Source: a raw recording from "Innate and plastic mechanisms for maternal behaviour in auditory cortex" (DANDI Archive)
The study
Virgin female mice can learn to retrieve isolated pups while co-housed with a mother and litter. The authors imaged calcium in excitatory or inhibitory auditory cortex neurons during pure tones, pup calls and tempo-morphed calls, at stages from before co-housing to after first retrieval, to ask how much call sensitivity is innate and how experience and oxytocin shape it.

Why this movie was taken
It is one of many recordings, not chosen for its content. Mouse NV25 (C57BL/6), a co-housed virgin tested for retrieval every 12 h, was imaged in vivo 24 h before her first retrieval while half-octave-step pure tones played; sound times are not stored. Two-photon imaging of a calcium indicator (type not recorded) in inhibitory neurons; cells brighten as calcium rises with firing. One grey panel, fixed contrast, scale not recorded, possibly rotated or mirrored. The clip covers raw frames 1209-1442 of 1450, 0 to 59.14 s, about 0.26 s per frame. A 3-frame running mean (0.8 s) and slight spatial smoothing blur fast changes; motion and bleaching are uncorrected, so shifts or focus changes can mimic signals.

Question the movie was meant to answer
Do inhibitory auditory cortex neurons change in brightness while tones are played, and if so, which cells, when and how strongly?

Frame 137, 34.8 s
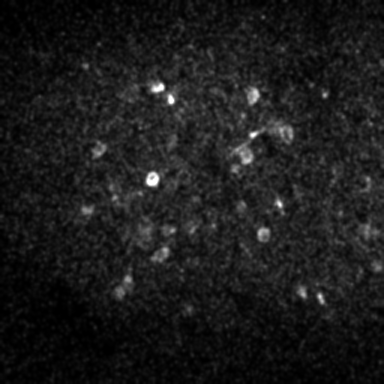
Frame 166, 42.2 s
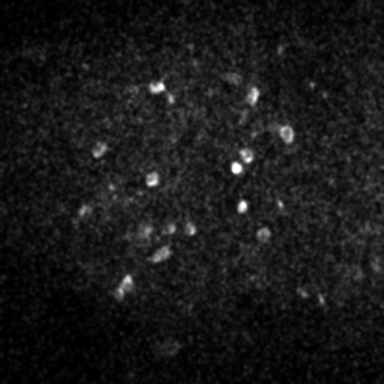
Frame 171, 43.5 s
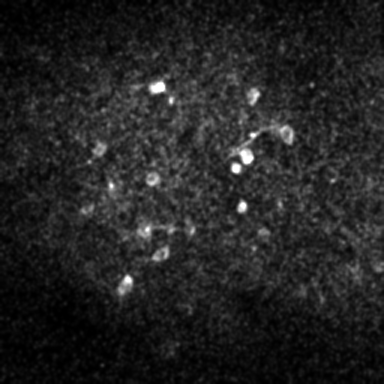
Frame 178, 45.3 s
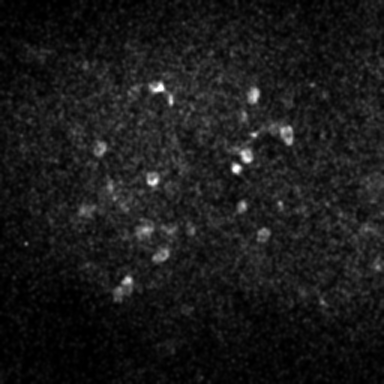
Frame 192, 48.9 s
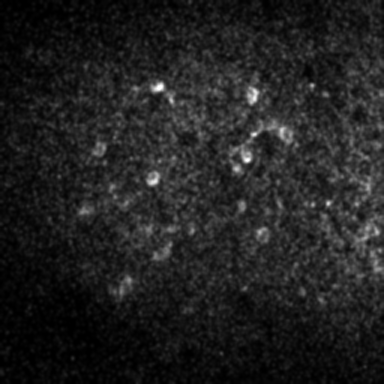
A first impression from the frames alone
Two small interneurons outlast the shared response by seconds. Seen: both start to brighten by 37.4 s, about a second before the 38.4 s step, and exceed three times their earlier level by 39.2 s. They remain bright at 40.5, 42.2 and 43.5 s, while the neuropil glow and the lower-left somata recruited with them have faded. The lower soma then dims by 44.5 s and the central one about 2 s later. Known: calcium usually clears from somata over about a second or so unless firing continues. Inference: they may fire persistently in a shared state or belong to one interneuron subtype. Both are compact with no visible dark nucleus. A tone response alone does not explain the early start or the long plateau. A held change of depth is the main rival, but it would have to triple these two while the rimmed neuron stays sharp.

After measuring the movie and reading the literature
Small interneurons brightening together for several seconds
In a mouse's hearing cortex, two small inhibitory nerve cells and a third nearby brightened together once and stayed bright for about four to seven seconds, starting before a probable tone; their brightness also rose and fell together at other times.

What is seen is one event. A (237,168) and B (242,206) start to brighten at frames 146-147, about a second before the population step at frame 151, and reach five times baseline. A third small cell, C, joins. Clipping makes the top look flat; unsaturated pixels show a peak and then a lower, uneven shelf. Even so, the signal outlasts the norm: 4 of 4 cells responding once at 34 s fall below 10% of peak within 2.1 s, while A, B and C take 8.2, 5.6 and 5.1 s. 

The evidence against a special state is substantial. A rise before the inferred tone happens at 1 of 11 tones, and A and B drift above threshold at other times too. Tone times are inferred from a 5.12 s rhythm in population brightness, not stored. Long events are common: 40 of 188 cells or ROIs in the five other movies. 

Shared drive is better supported. Before the event, 3 of 3 pairs correlate, A-B most strongly of all 171 pairs (0.75), while A's touching neighbour does not follow it (0.13). The same field appears in the naive baseline movie (registration r = 0.90). There 2 of 3 pairs hold firmly; A-B falls from 0.63 to 0.33 once slow drift is removed, and B-C is weak (0.24-0.29). Prolonged high periods repeat clearly only in A. 

Could the recording or processing have produced it? The 0.8 s running mean moves an onset by at most one frame and cannot make a five-second shelf; fixed contrast did create the flat top; the clip covers 234 of 1450 raw frames, so recurrence cannot be judged. Uncorrected depth is the live artefact. Lateral shifts are within 0.6 px, and neighbour G and the rims change little, but my focus test failed its positive controls, so depth stays at about 12%. 

Cause and mechanism are untested: no spikes, behaviour, markers or z-stack. Small profiles fit VIP-like cells or off-centre sections. The nearest paper I opened, PMC9279161, shows that V1 interneurons of one type co-vary with each other and with brain state. What remains new is two or three auditory-cortex cells co-varying at two stages of one mouse. The source abstract does not mention it; the paper could not be opened. The observation is confirmed with corrections; the interpretation is partly supported; interest is modest.

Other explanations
1. Held change of depth. For: uncorrected movie; a depth axis could make the same cells co-vary in both sessions; the naive movie drifts (match to its own mean rises from 0.79 to 0.93); process I vanishes near 39 s. My focus test cannot decide: blurring raised its score and mixing in 50% of the naive-session image did not lower it (0.934 against 0.916). Against: touching neighbour G stays at 1.2-1.4x in most frames (1.8x at 43.8 s) while A rises 5x, and rim/centre ratios of G, H, J, L, M, N and K show no sustained shift. About 12%. 

2. One calcium load clearing slowly (buffering or indicator saturation). For: brightest responders, clipped peaks, M also decays more slowly than the 4 controls. Against: unsaturated pixels fall and re-rise (A near 42 s, B near 42 and 43.8 s) and the ramp precedes the step. About 13%. 

3. Ordinary responses to successive tones. For: population brightness follows a 20-frame (5.12 s) grid, score 60.8 against a shuffled 99th percentile of 46.0, and all 3 cells jump by about 660 units at frame 151. Against: early onset, but that is 1 of 11 tones. A contributor. 

4. Neuropil or neighbour contamination: neuropil subtracted; A-G only 0.13. Under 3%.

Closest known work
Nearest opened: PMC9279161 (Bugeon et al. 2022, passages). Two-photon imaging of identified inhibitory cells in mouse V1, layers 1-3. Same: spontaneous activity is more correlated within a subclass, type or subtype, and one transcriptomic axis predicts correlations and state modulation. Differs: visual cortex, identities known, no maternal experience, not about single multi-second events. Left as new: only the same cells in auditory cortex co-varying at two stages, firm for 2 of 3 pairs in one mouse. 

PMC4460767 (Mesik et al. 2015, passages): VIP cells in anaesthetised A1, 50 ms tones, intensity-selective; passages read do not describe multi-second activity. 

PMC6751373 (passages): movement and optogenetic VIP activation in auditory cortex; heterogeneous spontaneous-rate changes; spikes, not imaging. 

PMC8387235 (passages): same paradigm, auditory-cortex photometry only. 

PMC8376248 (abstract only): ensembles stable for weeks, pyramidal cells of visual cortex. 

A recalled 'cooperative subnetworks' interneuron study was not found and is not used.

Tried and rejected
Flat plateau: partly clipping. Exactly two cells: C joins. Plateaus as special: rejected, 40 of 188 ROIs in the other 5 movies have events this wide, including excitatory cells (crude baseline, so slow drifts are counted). Second ensemble J-K2-O-P: rejected, J-O drops from 0.67 to 0.14 and O-P from 0.65 to -0.19 without the 34 s event. Pre-tone rise as a habit: rejected, 1 of 11. Plateau repeating in all three cells: rejected, clear only in A. Focus test: three positive controls gave blur up (0.93), 25-75% mixing not clearly down (0.938, 0.934, 0.900), and only full replacement (0.838) or a 2 px shift (0.833) clearly down, so it is not evidence against a depth change. Stability of the whole correlation pattern: first r = 0.41, but 0.26-0.39 with frames 1-140 and the naive burst removed, and the same without A, B and C (0.26-0.35), so it is not specific to this group and could reflect depth.

